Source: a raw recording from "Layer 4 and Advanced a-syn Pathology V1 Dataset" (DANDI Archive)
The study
Alpha-synuclein preformed fibrils, which seed Lewy-like aggregates, were injected into mouse primary visual cortex (V1). Neuronal calcium was imaged there in vivo to follow layer 4 activity 3-6 months after injection and, in another mouse line, advanced pathology at 11-13 months.

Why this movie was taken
It is one of many runs in the collection, labelled DG (read as drifting gratings), from live Scnn1a-Cre:GCaMP8s mouse 1305 at 6 months. The file does not say whether this mouse got fibrils or was a control. Two-photon imaging shows GCaMP8s, targeted mainly to layer 4 excitatory neurons; it brightens when they fire and does not label aggregates. Left: fluorescence, fixed contrast, gamma 0.8. Right: same field, rise above each pixel's 30th percentile in this clip, 0% (black) to +153% (white); fine speckle is noise, embossed edges are tissue motion. The clip covers 0-59.6 s in 150 frames, 0.4 s apart, each averaging 4 raw frames (10 Hz), from raw frames 62-661 of 1500. Averaging and smoothing hide fast events; frames were rigidly aligned. Stimulus times and spatial scale are not recorded. The picture may be rotated or mirrored.

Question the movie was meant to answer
How does the calcium signal of labelled V1 neurons behave over time during a visual stimulation run, in which cells, and is any of it shared between cells?

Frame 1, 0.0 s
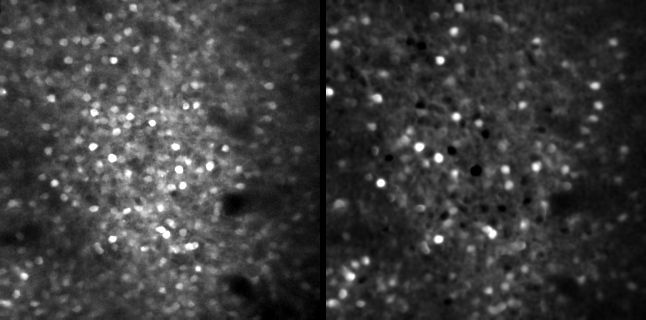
This is the input stage of mouse visual cortex: excitatory layer 4 neurons in V1, which normally receive visual signals from the thalamus, amplify them through local recurrent connections and pass them mainly to layer 2/3. When a neuron fires, calcium enters through voltage-gated channels and binds GCaMP8s, so its soma brightens and then fades as calcium is cleared. In healthy V1, many such cells prefer particular grating orientations or directions, so a drifting grating should recruit subsets, while arousal or locomotion can shift activity more broadly. The run probes whether this population responds selectively or together; fibril-seeded synuclein could alter that, but this mouse's treatment is unknown.

At the opening, the network is already active, but unevenly. Several dozen scattered somata stand well above their own low level, some beside neighbours showing little rise, while a few sit black, at or below theirs. Those dark cells are probably quiet now and more active for much of the clip, rather than inhibited. The tissue between somata is also modestly raised, consistent with shared activity in axons and dendrites, though out-of-focus light or slow drift could contribute. The large unlabelled gaps are probably blood vessels. One frame cannot show whether a stimulus is on.

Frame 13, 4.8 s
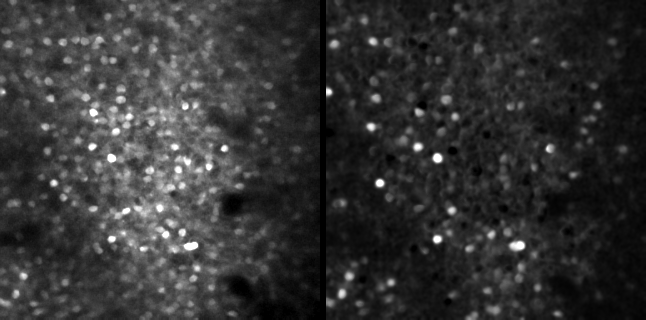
The active set of layer 4 neurons is turning over rather than rising or falling as one. Many somata that were high at the opening, including several in the centre and a touching pair below it, start to fade over the first few seconds, as expected when firing slows and calcium is cleared. From about 2.4 s, different cells take over: another touching pair near the first brightens strongly and stays high, followed by scattered cells elsewhere. The tissue around that pair rises with it, more than tissue farther away, and stays up until 4.4 s, suggesting sustained local input or neurite activity.

A grating changing or starting could drive such a switch, as could spontaneous activity; without stimulus times these cannot be separated. A few somata stay high throughout. GCaMP8s usually decays within about a second, so they probably keep firing, though unusually high resting calcium is possible. The darkest central neuron climbs back to about its own low level by 4.4-4.8 s, so its quiet state was temporary.

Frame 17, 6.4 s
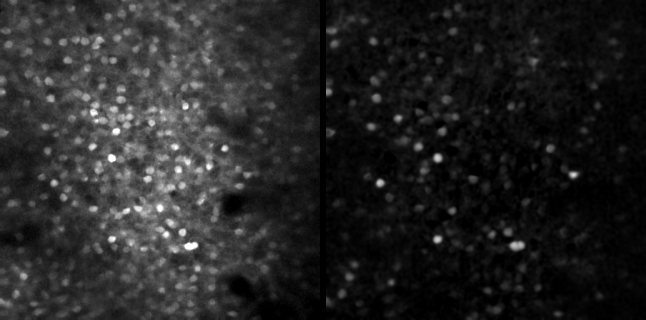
The layer 4 population is quietening together, though individual neurons still follow their own time courses. Most raised somata fade over these 1.6 s, and the tissue between them falls too, most sharply after 6.0 s, when it drops from about 18% to 7% above its low level within 0.4 s and reaches that level in places. A shared loss of drive, such as a grating ending or arousal dropping, would lower both.

Some cells run against this trend. One neuron near the large vessel-like gap brightens from 5.2 s and stays high, while one beside a persistently bright central cell rises by 5.6 s and then weakens. New firing therefore continues in a few cells, probably through different tuning or local input. The touching pair declines slowly, its brighter member falling until the two come closer, so their activity is only partly shared.

The darkest central neuron's recovery did not last: it dips again from 5.2 s and by 6.4 s is about as far below its own low level as it was during the first second.

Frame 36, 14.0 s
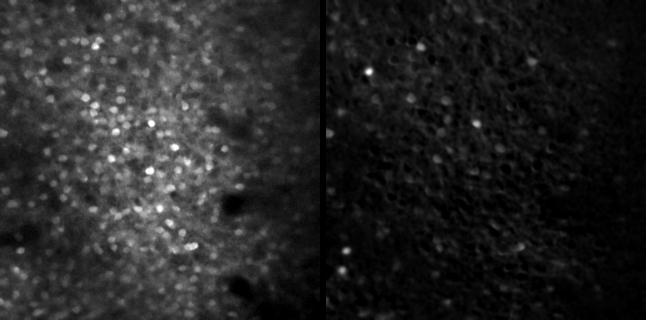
The layer 4 population goes through a brief shared rise, a deep lull and a partial return, with the active set narrowing to different neurons. By 7.6 s two nearby central neurons have brightened sharply after the surrounding tissue rises at 7.2 s. Tissue and most somata then fall, reaching their lowest level of this stretch at 10.4 s, as if common visual or arousal-related drive had waned.

Individual neurons then diverge. Of the central two, one recovers only partly while the other brightens strongly again around 12-13 s, so their shared event did not make them partners. A few neurons toward the field's edge also stay high, probably through their own tuning or local input. The touching pair and the persistently bright central cell fade, making constantly high resting calcium less likely for that cell.

The darkest central neuron is dark again at 7.6 s but raised by 12.8 s, supporting a pause in a usually active cell. The faint widespread rise at 13.6-14.0 s is probably a weak shared signal: the tissue slips sideways by a fraction of a cell, which embosses its edges but would not raise its average brightness.

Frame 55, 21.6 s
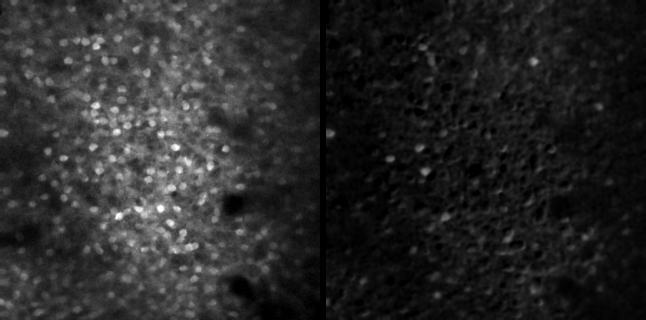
The layer 4 population passes through another brief, regional activation and a deep lull, then a different small set of neurons takes over. By 14.8 s a neuron beside the already bright upper-left cell joins it as several weaker somata nearby stand out; the tissue on that side is still raised while the side with the round vessel-like gaps has fallen to its low level, suggesting shared local drive. By 16.0 s the tissue and nearly all somata are at or below their low level. The raw image stays sharp, so defocus is an unlikely main cause; reduced visual or arousal-related drive is more plausible.

The upper-left pair fades over more than a second, slower than GCaMP8s decay alone, so firing probably tapers off. By 19.2 s two other neurons, left of centre, are active; they stay raised through 20.4 s and weaken by 21.6 s. A neuron nearer the upper edge brightens by 20.0 s and persists, while the central neuron that was darkest at the opening falls below its low level again. This fits differently tuned subsets, but also spontaneous turnover. Tissue also recovers weakly and unevenly between 17 and 22 s, without any one rise becoming a field-wide burst.

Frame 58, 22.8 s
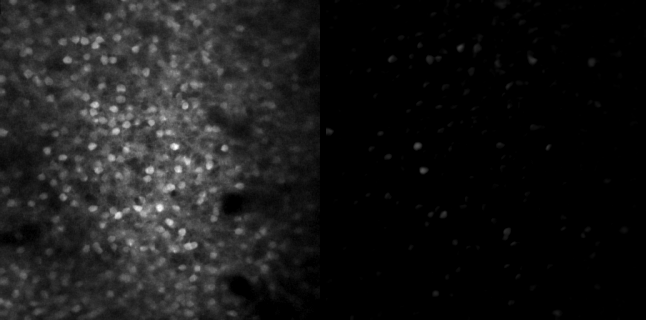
The layer 4 population drops into another shared lull, after one last burst of firing in a neuron left of centre. That cell, the lower of the two noted at 19.2 s, is reactivated at 22.0 s, stays bright at 22.4 s and fades by 22.8 s. Its earlier companion is not reactivated and keeps fading, while a third neuron just above the lower cell strengthens with it and outlasts it, so partnerships among these neighbours are loose. The neuron nearer the upper edge, previously persistent, also weakens.

Tissue between somata rises slightly at 22.0 s, then falls by nearly a quarter in 0.8 s, to well below its low level at 22.8 s, leaving only scattered somata faintly raised. Nearly every soma falls with it and all stay sharp, as expected if waning common visual or arousal-related drive quiets neurites and somata together. A small depth change cannot be excluded, but the tissue barely moves sideways.

Deep lulls near 10.4, 16.0 and now 22.8 s are roughly 6 s apart, possibly following a repeating stimulus, but three are too few to establish a rhythm.

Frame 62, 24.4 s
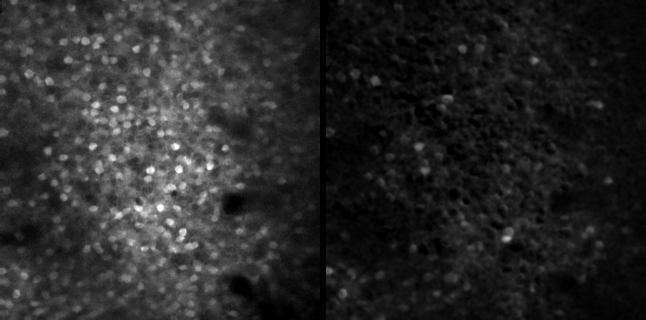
The layer 4 population stays in its lull until 23.6 s, while one neuron starts firing against the trend. In a touching pair below the centre, the lower cell is the fainter at 22.8 s, matches its neighbour by 23.2 s, then climbs steadily and clearly outshines it by 24.4 s. Its rise begins before the wider change, so it probably reflects a selective increase in firing; the partner rises later and less, so they share drive only in part. Left of centre, the upper cell that strengthened at 22.0 s stays raised throughout, while the lower one dips by 23.6 s and then partly recovers.

From 24.0 s the tissue between somata brightens broadly, by about a quarter within 0.8 s, and by 24.4 s several scattered somata stand out. Nearly all central somata rise with the tissue; those that look black have risen less than their surroundings or are edged by a slight sideways slip, and have not fallen silent. Renewed visual or arousal-related drive is the likeliest cause, since such a slip cannot brighten the whole field.

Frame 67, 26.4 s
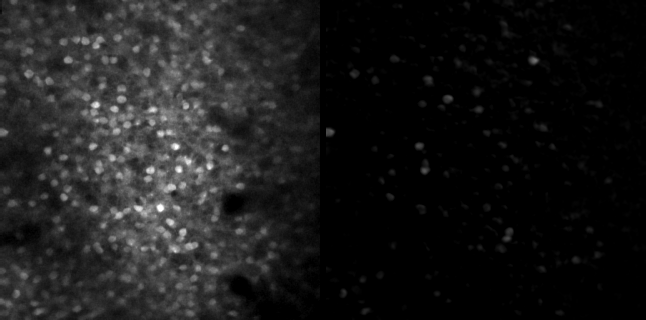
The layer 4 population's broad rise peaks at 24.8 s and subsides, leaving a few neurons on separate time courses. In the touching pair below the centre, the upper cell catches up with its neighbour at 24.8 s, then both fade together through 26.4 s. They therefore share this burst more closely than its onset suggested, probably through common input. In the left-of-centre pair, the lower cell holds its level as the tissue falls while the upper fades, so it is the brighter by 25.6 s; its firing probably follows its own tuning or local input. A neuron at the left edge also brightens by 24.8-25.2 s and persists, as does one in the upper right. Several of these cells were active in the rise before the 22.8 s lull, so the same set has been recruited again.

Between 26.0 and 26.4 s the tissue drops abruptly below its low level, and nearly every soma falls with it although the tissue hardly moves. Sideways movement cannot explain that; a sudden shared loss of drive fits, and GCaMP8s is fast enough to follow it. Coming only 3.6 s after the last lull, this drop weakens the suggested 6 s rhythm.

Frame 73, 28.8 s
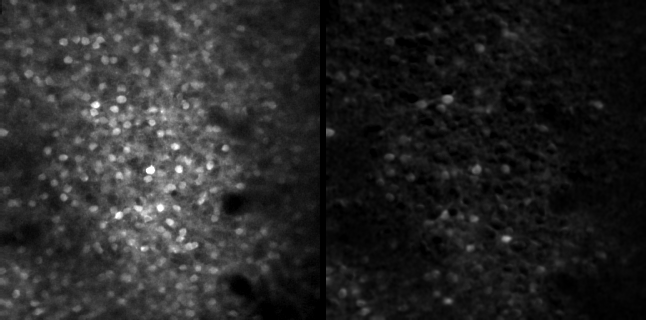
The layer 4 population reaches another deep lull at 26.8 s, then partly reactivates with a partly new active set. Both the left-of-centre pair and the upper-right neuron lose most of the activity they carried out of the last burst, while the left-edge neuron stays high through 28.4 s before weakening.

In the touching pair below the centre, the lower cell starts climbing again by 27.6 s, before the main tissue rise, and stays bright while its upper partner stays low. This repeats its early start at 23 s, but this time the partner does not follow, so their common input is probably only part of what drives each.

Between 28.0 and 28.8 s the tissue around the central somata brightens by about an eighth, and a central neuron and one in the upper left brighten strongly with it. The central cell is the one that was darkest at the opening, so it again becomes active as a different set takes over. Renewed visual or arousal-related drive would fit. The dark-edged somata come from a small sideways offset that barely changes during this rise; over nine in ten central somata brighten, so the black ones have not gone silent.

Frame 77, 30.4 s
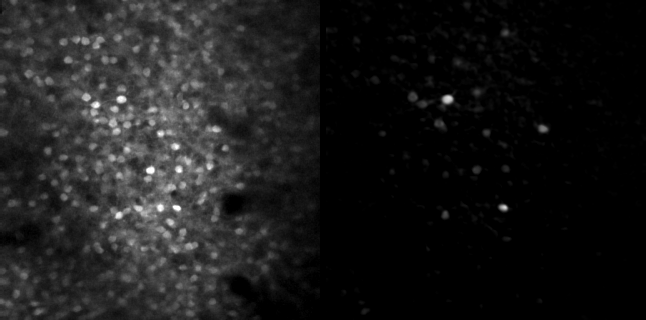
The layer 4 population sinks into another lull, but a handful of neurons fire more strongly as it does. Tissue between somata falls steadily, reaching its low level across the lower half by 30.0 s and nearly everywhere by 30.4 s. The tissue hardly moves during this fall, so waning common visual or arousal-related drive fits better than a settling brain.

Activity passes between nearby cells. Below the centre, the lower cell of the touching pair fades after 28.8 s, while a neuron just above the pair, weak at 28.8 s, switches on by 29.2 s, peaks around 29.6-30.0 s and stays high. The raw image brightens with it, supporting real firing. The upper-left neuron keeps strengthening, another near the vessel-like gap climbs through 30.4 s, and a cell to the left of the upper-left neuron joins at 30.0 s, then weakens. Their staggered timing suggests separate tuning or local input rather than one shared burst. The once-dark central neuron declines slowly, so it probably keeps firing at a falling rate.

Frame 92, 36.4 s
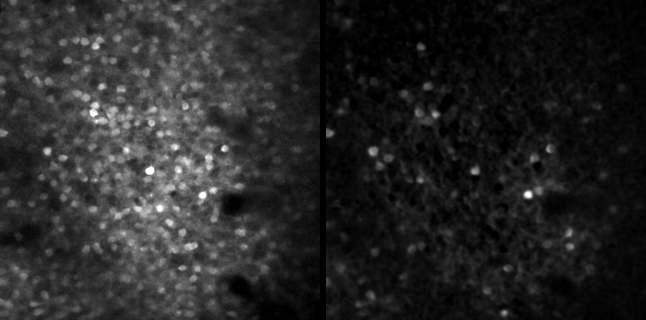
The layer 4 population stays in a long lull broken by shallow returns near 32.0 and 34.0 s, then enters another broad rise with a largely new active set. The cells carried over from the last burst revive briefly with the 32.0 s return, then fade by 33.6 s. The once-dark central neuron and a smaller neighbour above it also switch on at 31.6-32.0 s, but they stay bright as the tissue drops to one of its lowest levels at 32.8 s, so shared drive may start their firing while tuning or local input sustains it. An upper-left neuron starts at 33.2-33.6 s, during the lull. The central cell peaks near 34.8-35.2 s and then declines.

A neuron beside the upper round vessel-like gap switches on by 34.4 s, brightens strongly by 35.2 s and stays high. Faint signal radiating from it at 35.2 s may be calcium in its dendrites. Its adjacent neighbour joins only by 36.0-36.4 s, as cells at the lower right also strengthen. Renewed visual or arousal-related drive fits; tissue is most strongly raised around that gap and the lower right, so the input may be regional.

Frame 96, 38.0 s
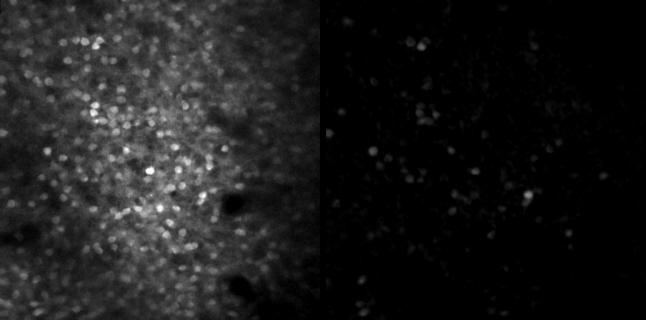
The layer 4 population comes down from its broad rise, and neurites and somata leave it at different speeds. The tissue peaks around 36.8 s, when many central somata look black and edged; most of these marks fade by 37.2 s. They come from a brief sideways slip and from cells that rose less than their surroundings, not from silenced neurons. Tissue around and above the neuron beside the upper vessel-like gap stays faintly raised at 37.2 s, suggesting local neurite activity, before nearly all tissue reaches its low level by 37.6-38.0 s. Waning visual or arousal-related drive would fit.

That neuron fades more slowly than GCaMP8s decay alone would predict, so it probably keeps firing at a falling rate. Its side neighbour largely drops out, while a weaker cell touching its underside emerges by 38.0 s. A compact upper-left group also fades gradually after 36.8 s, its members declining together, consistent with common input. Meanwhile neighbours of an already raised cell near the upper edge join it, and a small cell near the central neuron keeps its modest signal, so a few neurons hold out as the population quietens.

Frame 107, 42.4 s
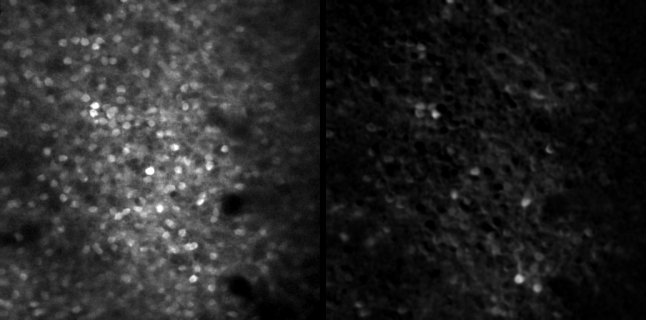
The layer 4 population reaches a very deep lull at 38.8 s, then a new broad rise carries different neurons. At 39.6 s the once-dark central neuron and part of the upper-left group brighten. The central cell has a first peak at 40.0 s and then declines, while one upper-left member stays high through 42.4 s.

Activity also passes between touching cells: the neuron followed since 34.4 s fades by 39.6 s, and the cell on its underside overtakes it by 41.6 s and keeps climbing, so they share little moment-to-moment drive. Beside the lower gap, another neuron appears at 40.8 s, dips, then fires strongly by 42.4 s, joined by a neighbour. A thin process above it brightens with it, probably a dendrite.

The tissue rise is regional at first: at 40.8 s the side with the round gaps is well above its low level while the opposite upper-left side is below it, and by 41.6 s the rise has spread across the field. The tissue hardly moves sideways between 40.4 and 42.0 s, so input reaching one part of the field before the rest is the likeliest reading, although a local depth change cannot be ruled out.

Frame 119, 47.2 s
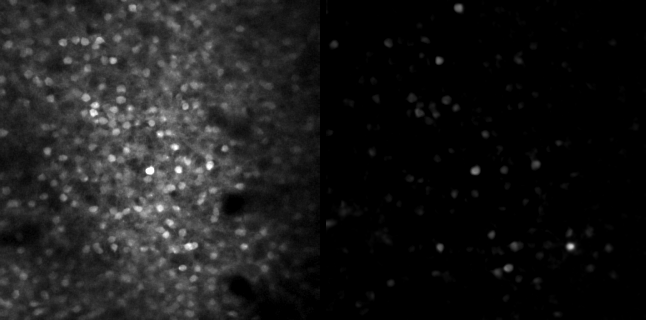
The layer 4 population moves from its broad rise into a clustered central burst, then a deep lull that leaves sparse firing. By 43.2 s the cell beneath its neighbour at the upper round gap has passed its peak, while the once-dark central neuron reactivates strongly. It then declines slowly through 47.2 s, probably because firing continues at a falling rate.

By 44.8 s several neurons between it and the vessel-like gaps brighten together, also clearly in the raw image, and weaken together by 46.4-47.2 s, suggesting shared tuning or local recurrent input. A distant upper-left cell and one in the lower field lead them by about 0.4 s, so the recruitment is not only local. The lower-gap cell fades on its own schedule.

Tissue falls below its low level by 47.2 s, and nearly all somata fall with it, as expected when shared drive wanes. Scattered somata stay raised without it, supporting genuine firing. Between the two round gaps, a neuron switches on by 46.8 s and fires strongly at 47.2 s, just below one that was active at 43.2 s, so these neighbours are not synchronised.

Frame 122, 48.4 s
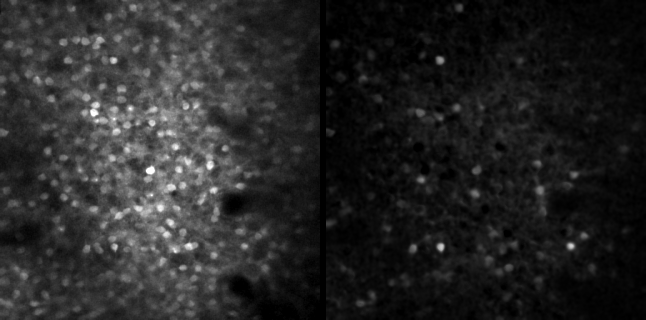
The layer 4 population leaves its lull for another broad rise, while individual neurons keep their own schedules. Between the round gaps, the neuron that fired strongly at 47.2 s stays bright throughout, probably through continued firing. The once-dark central neuron keeps weakening, but the cell just below it rises by 47.6 s and holds, so these neighbours are driven differently. Left of the lower centre, another neuron strengthens by 48.0 s, and its neighbour joins clearly by 48.4 s, suggesting partly shared input with staggered recruitment.

Tissue first brightens in the centre and lower centre, then across most of the field by 48.4 s. Renewed visual or arousal-related drive fits, since about nine in ten central somata rise too. Those that look black have mostly risen less than the tissue around them, so neurites brighten more than quiet cell bodies. A soma beside the upper gap brightens with a strip beneath it; this could be a calcium-filled dendrite, but movement along the vessel-like edge could mimic one.

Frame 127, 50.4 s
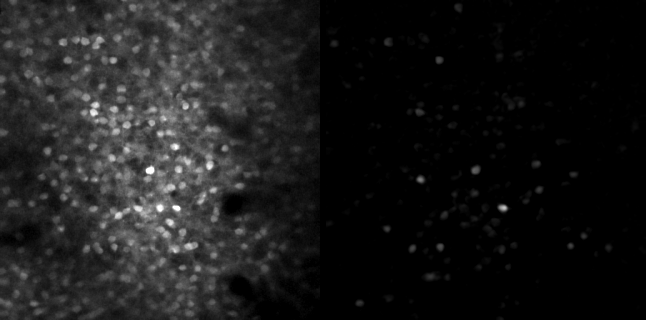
The layer 4 population falls from its broad rise into a deep lull, as one lower-central neuron switches on strongly. That cell emerges at 49.6 s, brightens sharply by 50.0 s and stays high at 50.4 s. The raw image brightens with it while surrounding tissue drops, so this is probably genuine, selectively driven firing.

Most black central somata vanish by 49.2 s because the tissue around them falls back to their level; the tissue itself hardly moves. The fall therefore looks like waning shared drive in neurites more than settling movement. Beside the upper gap, the soma and the strip beneath it are bright together at 48.4-48.8 s. The strip then nearly disappears by 49.6 s although tissue is slightly raised again, which favours a calcium-filled neurite over movement.

The neuron between the gaps finally fades. In the pair left of the lower centre, the brighter cell weakens until the two match by 49.6-50.0 s. The once-dark central neuron stops declining and holds, while the cell just below it fades, again showing separate drive.

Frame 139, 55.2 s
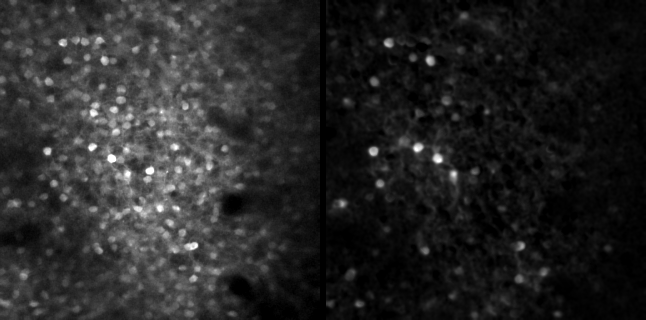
The layer 4 population ends a quiet stretch with a strong, nearly simultaneous burst in a subset of neurons. Until about 53.6 s little fires: the lower-central cell that switched on at 50 s fades by 52.0 s, while the once-dark central neuron strengthens at 52.4 s and stays bright with few companions, probably through its own tuning or local input. Shifting soma edges at 52.8-53.6 s come largely from tissue movement.

An upper-left neuron leads from 54.4 s and peaks at 54.8 s. Between 54.4 and 55.2 s, three neurons in a diagonal row beside the central cell jump to very bright, the lowest about 0.4 s ahead of the top one, with one farther left and two in the upper left. The row also brightens in the raw image, so this is real firing. The central neuron falls as they rise, and the early upper-left cell weakens by 55.2 s, so recruitment is selective rather than global.

Tissue around the row rises about twice as much as tissue elsewhere, with a streak below its lowest cell, probably neurites carrying shared input, though out-of-focus light contributes. A new grating or an arousal change could drive this.

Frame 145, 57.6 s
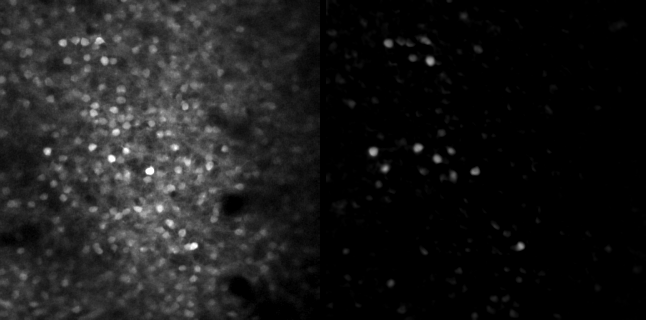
The layer 4 burst winds down into another lull, but its cells stay active well after the surrounding tissue goes quiet. The three row neurons and the one farther left remain raised through 57.6 s. The row fades over more than 2 s, longer than GCaMP8s decay alone, so firing probably continues at a falling rate. The streak below the lowest row cell largely disappears by 56.4 s, ahead of its soma; thin neurites generally clear calcium faster.

The upper-left two peak later, around 56.0-56.4 s, alongside a lower-central neuron, so the burst's shared onset leads to different time courses. Tissue falls from about 10% above its low level at 56.4 s to below it by 57.2 s, with little displacement, so waning shared drive is the likeliest cause.

Against this fall, the once-dark central neuron reactivates by 56.8 s as the row weakens, and a cell just below the far-left neuron brightens clearly at 57.2 s. Their separate timing probably reflects different tuning or local input.

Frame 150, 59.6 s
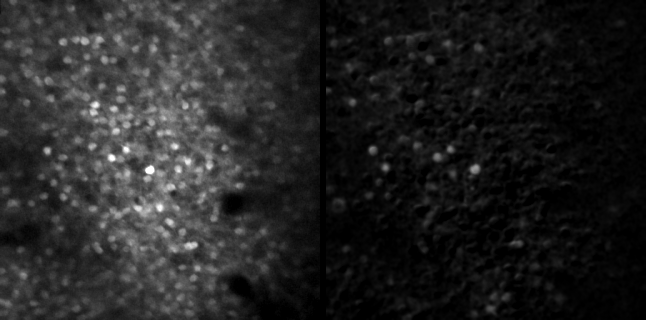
The layer 4 population finishes a lull, then enters another broad rise as the clip ends. Until 58.8 s, tissue stays below its low level while the burst's survivors fade gradually: the far-left neuron, the upper-left two and the row, whose top cell weakens more than the middle one. The lower-central neuron also declines until it nearly matches its touching neighbour by 59.6 s. These slow tails probably reflect tapering firing in selected cells after shared drive has waned.

From 59.2 s tissue brightens across the field. The once-dark central neuron strengthens again, as do the middle row cell, a smaller cell above the central neuron, and the cell below the far-left neuron. All of these were active during the burst or its decline, so this rise begins by re-exciting recent cells rather than an obviously new set. Renewed visual or arousal-related drive fits: nearly all somata rise together, which the sideways slip seen in the edges cannot produce.

Across the clip, activity is partly shared in brief bursts and field-wide swings, yet neighbours often diverge. Without stimulus times or treatment identity, neither grating tuning nor a synuclein effect can be inferred.

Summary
Layer 4 excitatory neurons in V1 receive thalamic visual input, amplify it through recurrent connections and pass it on. Calcium entry during firing brightens GCaMP8s in their somata and neurites. The clip opens, about 6 s into the recording, with its most widespread activity: around a hundred raised somata and tissue about a third above its low level (0 s). That set turns over by 4.8 s and most of it fades by 6.8 s. The population then alternates between brief, broad rises and lulls (deepest near 10.4, 16.0, 22.8, 26.8, 31-33, 38.8, 50.8 and 58.4 s) without a clear fixed period. Somata and tissue rise and fall together, so shared visual or arousal-related drive probably causes most of this. Successive rises usually bring a partly different active set, although much of the 20-22 s set returns at 24.4-25.6 s, and a few neurons fire through the lulls, as at 30.4 s. The clearest joint event comes at 54.4-55.2 s, when three neighbouring central neurons and a few distant ones switch on within 0.8 s. Their slow fading probably reflects tapering firing. Another broad rise begins at 59.2 s.

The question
The movie answers partly. It clearly shows cell-specific, changing activity: the raised somata at 0, 30.4 and 48.4 s are largely different, and selected cells are bright while tissue is at its low level (30.4, 33.6 and 50.4 s), several also in the raw image. Activity is shared at two scales. Field-wide, tissue and nearly all somata swing together within fractions of a second; once that common signal is removed, the average correlation between somata falls from 0.40 to 0.03 (part of the 0.40 is tissue light mixed into the somata). Locally, clusters fire together at 44.8 and 55.2 s, while touching pairs often diverge (27.6-28.8 and 39.6-41.6 s). Sideways tissue movement makes the embossed edges but not the broad rises: it is equally large in rises and lulls, and the edges are hidden in lulls only because the display cuts off below baseline. A depth change is not fully excluded. Without stimulus times, grating responses and tuning cannot be identified; without treatment identity, no synuclein effect can be inferred.

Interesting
1. The central neuron that is black at 0 s, among active neighbours, occupies the same place as the cell that is among the brightest at 34.4 and 59.6 s. It was low while the nearby row was bright at 0 and 4.8 s, and fell again as the row rose at 55.2 s. It may have different tuning or be suppressed when these neighbours fire, but after the opening the opposition is weak on average, so the cause is a guess; test with stimulus-aligned responses and partial correlations over the full run.

2. The field-wide swings are strongest in tissue, which in these mice includes dendrites of the labelled neurons. In layer 2/3 of V1, such neuropil signals are coherent over at least 200 μm and more so than cell firing (PMC5519560), and locomotion changes layer 4 responses (PMC5030095). A spontaneous run from another mouse of this study shows coherent swings of about half the size, so a grating is not required. Arousal is the leading guess; test with running and pupil records, a calcium-independent marker and stimulus times.

3. One rise can begin regionally: at 40.8 s tissue beside the round gaps is about 17% above its low level while the upper left is below its own. This could be retinotopic drive or a local wave of activity. I am fairly sure of the pattern and unsure of the cause; test against receptive-field maps and for repeats across all 1500 frames.

